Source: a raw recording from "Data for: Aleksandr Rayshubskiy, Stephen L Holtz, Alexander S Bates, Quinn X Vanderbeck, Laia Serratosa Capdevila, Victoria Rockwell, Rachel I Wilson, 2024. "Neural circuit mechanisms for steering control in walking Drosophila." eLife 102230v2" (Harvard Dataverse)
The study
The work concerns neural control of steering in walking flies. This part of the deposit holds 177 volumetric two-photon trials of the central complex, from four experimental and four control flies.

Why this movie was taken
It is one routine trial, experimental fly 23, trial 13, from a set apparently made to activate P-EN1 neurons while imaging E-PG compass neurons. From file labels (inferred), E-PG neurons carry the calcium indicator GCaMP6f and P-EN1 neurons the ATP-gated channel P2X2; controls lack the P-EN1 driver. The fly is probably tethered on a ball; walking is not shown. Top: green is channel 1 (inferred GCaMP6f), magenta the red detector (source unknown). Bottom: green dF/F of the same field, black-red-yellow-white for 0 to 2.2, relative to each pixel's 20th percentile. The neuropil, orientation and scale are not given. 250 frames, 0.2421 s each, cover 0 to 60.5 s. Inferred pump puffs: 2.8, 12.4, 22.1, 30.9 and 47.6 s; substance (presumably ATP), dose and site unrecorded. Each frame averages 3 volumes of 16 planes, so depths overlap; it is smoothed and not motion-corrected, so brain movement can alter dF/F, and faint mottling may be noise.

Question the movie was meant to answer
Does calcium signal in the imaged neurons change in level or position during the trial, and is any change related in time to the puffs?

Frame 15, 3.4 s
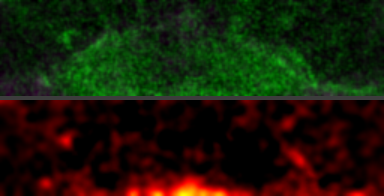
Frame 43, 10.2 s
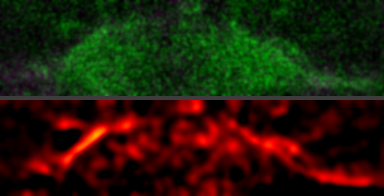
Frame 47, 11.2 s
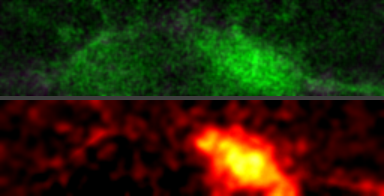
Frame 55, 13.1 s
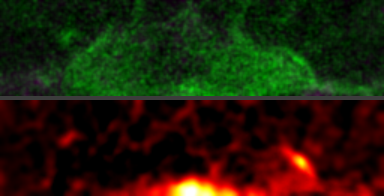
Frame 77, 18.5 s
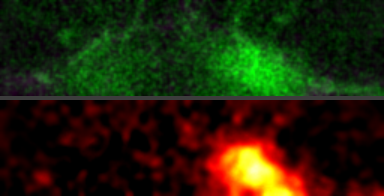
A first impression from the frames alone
The displaced activity seems to carry on round the ring in one direction instead of retracing its path. Frames: strong far-lobe activity begins about 2-2.5 s after the puffs at 2.8, 22.1 and 30.9 s, after the midline patch fades. At 36.2-36.4 s it spreads across the upper midline and then into the near lobe; fainter signs follow the earlier bouts. Inference: after the forced shift, the bump may keep rotating the same way. Possible causes are continuing asymmetric P-EN1 activity, a sustained turn caused by the shift, or a turn that completes a full circle to regain a preferred heading. An ongoing rotation that happened to align with the puffs also fits, since the cycle is roughly as long as the early puff intervals. Only the 36 s crossing is clear.

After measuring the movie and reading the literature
Displaced compass activity: three onward, one straight back
In one fly's recording, activity in its internal compass carried on in the same direction round the ring after three of five puffs, with only one clearly seen full circle and one of the three already moving before the puff, while other puffs and flies gave returns in the opposite direction, so this looks like ordinary variation around a published result.

The decisive test, the fly's walking, is not available, so why the activity moves is untested. Two tests that could be run went partly against the first reader: direction was mixed, and one of the three onward bouts began before its puff.

The fly's compass is a bump of activity in the ring-shaped ellipsoid body. By the source paper, puffs onto P-EN1 neurons make it jump, as if the fly had turned. In this trial the bump is in the right lobe before and at the bottom after all five puffs. Around four puffs its position is steady until the puff; at 22.1 s it had already moved about 75 degrees.

After three of five puffs (2.8, 22.1, 30.9 s) the bump moves on to the left lobe about 1.8-2.0 s after the puff. Once, at 34-37 s, it then crosses the top in order and reaches the right lobe, and this survives motion correction. The fainter signs after the other two are weaker: one has a delay before the right lobe lights, the other runs into a brain movement. After the 12.4 s puff the bump fades and reappears on the right by an unseen path. After 47.6 s it goes straight back before appearing on the left.

Over four puffed movies from three flies, 7 of 16 jumps with clear sign were followed by onward and 9 by backward movement; other settings gave 6-9 and 8-10. Fly 22, mostly backward, has the lower ring outside its field; without it the split is 5-8 against 4-6. So there is no fixed rule in either direction.

Projection matters. The lower ring is cropped, the view is oblique, and each frame averages 16 planes and three volumes, so angles are rough, fast sweeps can light two places in one frame, and the bump can be missed during dim gaps. This could create or hide a route, but not the ordered 36 s crossing. The movie is the whole trial, not an excerpt.

The likeliest account, inferred, is that the fly's own turns carry the bump, either back to a preferred heading or spontaneously. It returns near its starting angle after four of five puffs, but it also moves often without puffs: half the sampled windows away from puffs show shifts of 40 degrees or more. Lasting P-EN1 drive is less likely, given the pause and the reversal, but not excluded.

PMC12279373 reports the jump, compensatory turns, 40% returns and a typical, not invariable, shortest path. What is left is one clear long-way circle, of unknown cause: a minor variation.

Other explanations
1. Lasting asymmetric P-EN1 drive: about 0.15. Seen for: same direction in 3 of 5. Seen against: about 1.3 s at the bottom before moving on, a reversal by +1.5 s after the last puff, decay in place after the second. Not excluded without ball data.
2. A rotation already under way that coincides with puffs: about 0.12 for the set; for the 22.1 s bout it is favoured, since the phase had moved about 75 deg before the puff. Against for the set: phase steady before the other four; no circulation at 38.5-47 s, when the right lobe brightens three times. Hand-timed puffs explain why puffs meet the bump in one place.
3. Brain movement, projection or averaging as the whole effect: about 0.03. Edge streaks near 10.2, 48-49, 53.5 and 55.2 s are motion or partly so, but the 36 s crossing survives registration.
4. Something else: about 0.05.

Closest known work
Nearest: PMC12279373 (opened, relevant passages): same preparation, stimulus and jump-then-return result. Left as new: only that 3 of 5 jumps in one trial were followed by onward movement, once right round the ring.
PMC10881397 (opened, passages): corrective turns after environment jumps; anti-goal as an unstable point. No PEN1 puffs.
PMC10881393 (opened, passages): EPG bump rotates with virtual rotation, then corrective turns. Visual perturbation.
PMC5440168 (opened, passages): P-EN activation drives E-PG neurons, and the bump moves smoothly as the fly turns; the passages do not treat return paths.
Green et al. 2019 (cited by the source for PEN1 jumps and compensatory turns): not open under the id tried, not read. It could already show this.

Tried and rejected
A general onward rule: rejected, 7 onward and 9 retrace of 16; 6-9 against 8-10 over 24 settings. My earlier statement that all five onward or backward bouts start from a clean jump: withdrawn, 22.1 s was already moving. My earlier use of fly 22 as clear evidence for retracing: weakened, its lower ring is outside the field. Fixed-period rotation: does not fit 38.5-47 s. Brain motion as the whole effect: rejected by registration. Net unwrapped rotation: not used, dim gaps make it arbitrary. Fly 19 trial 11: unusable. Ten searches allowed, seven run: no full-circle report found, a limited search.

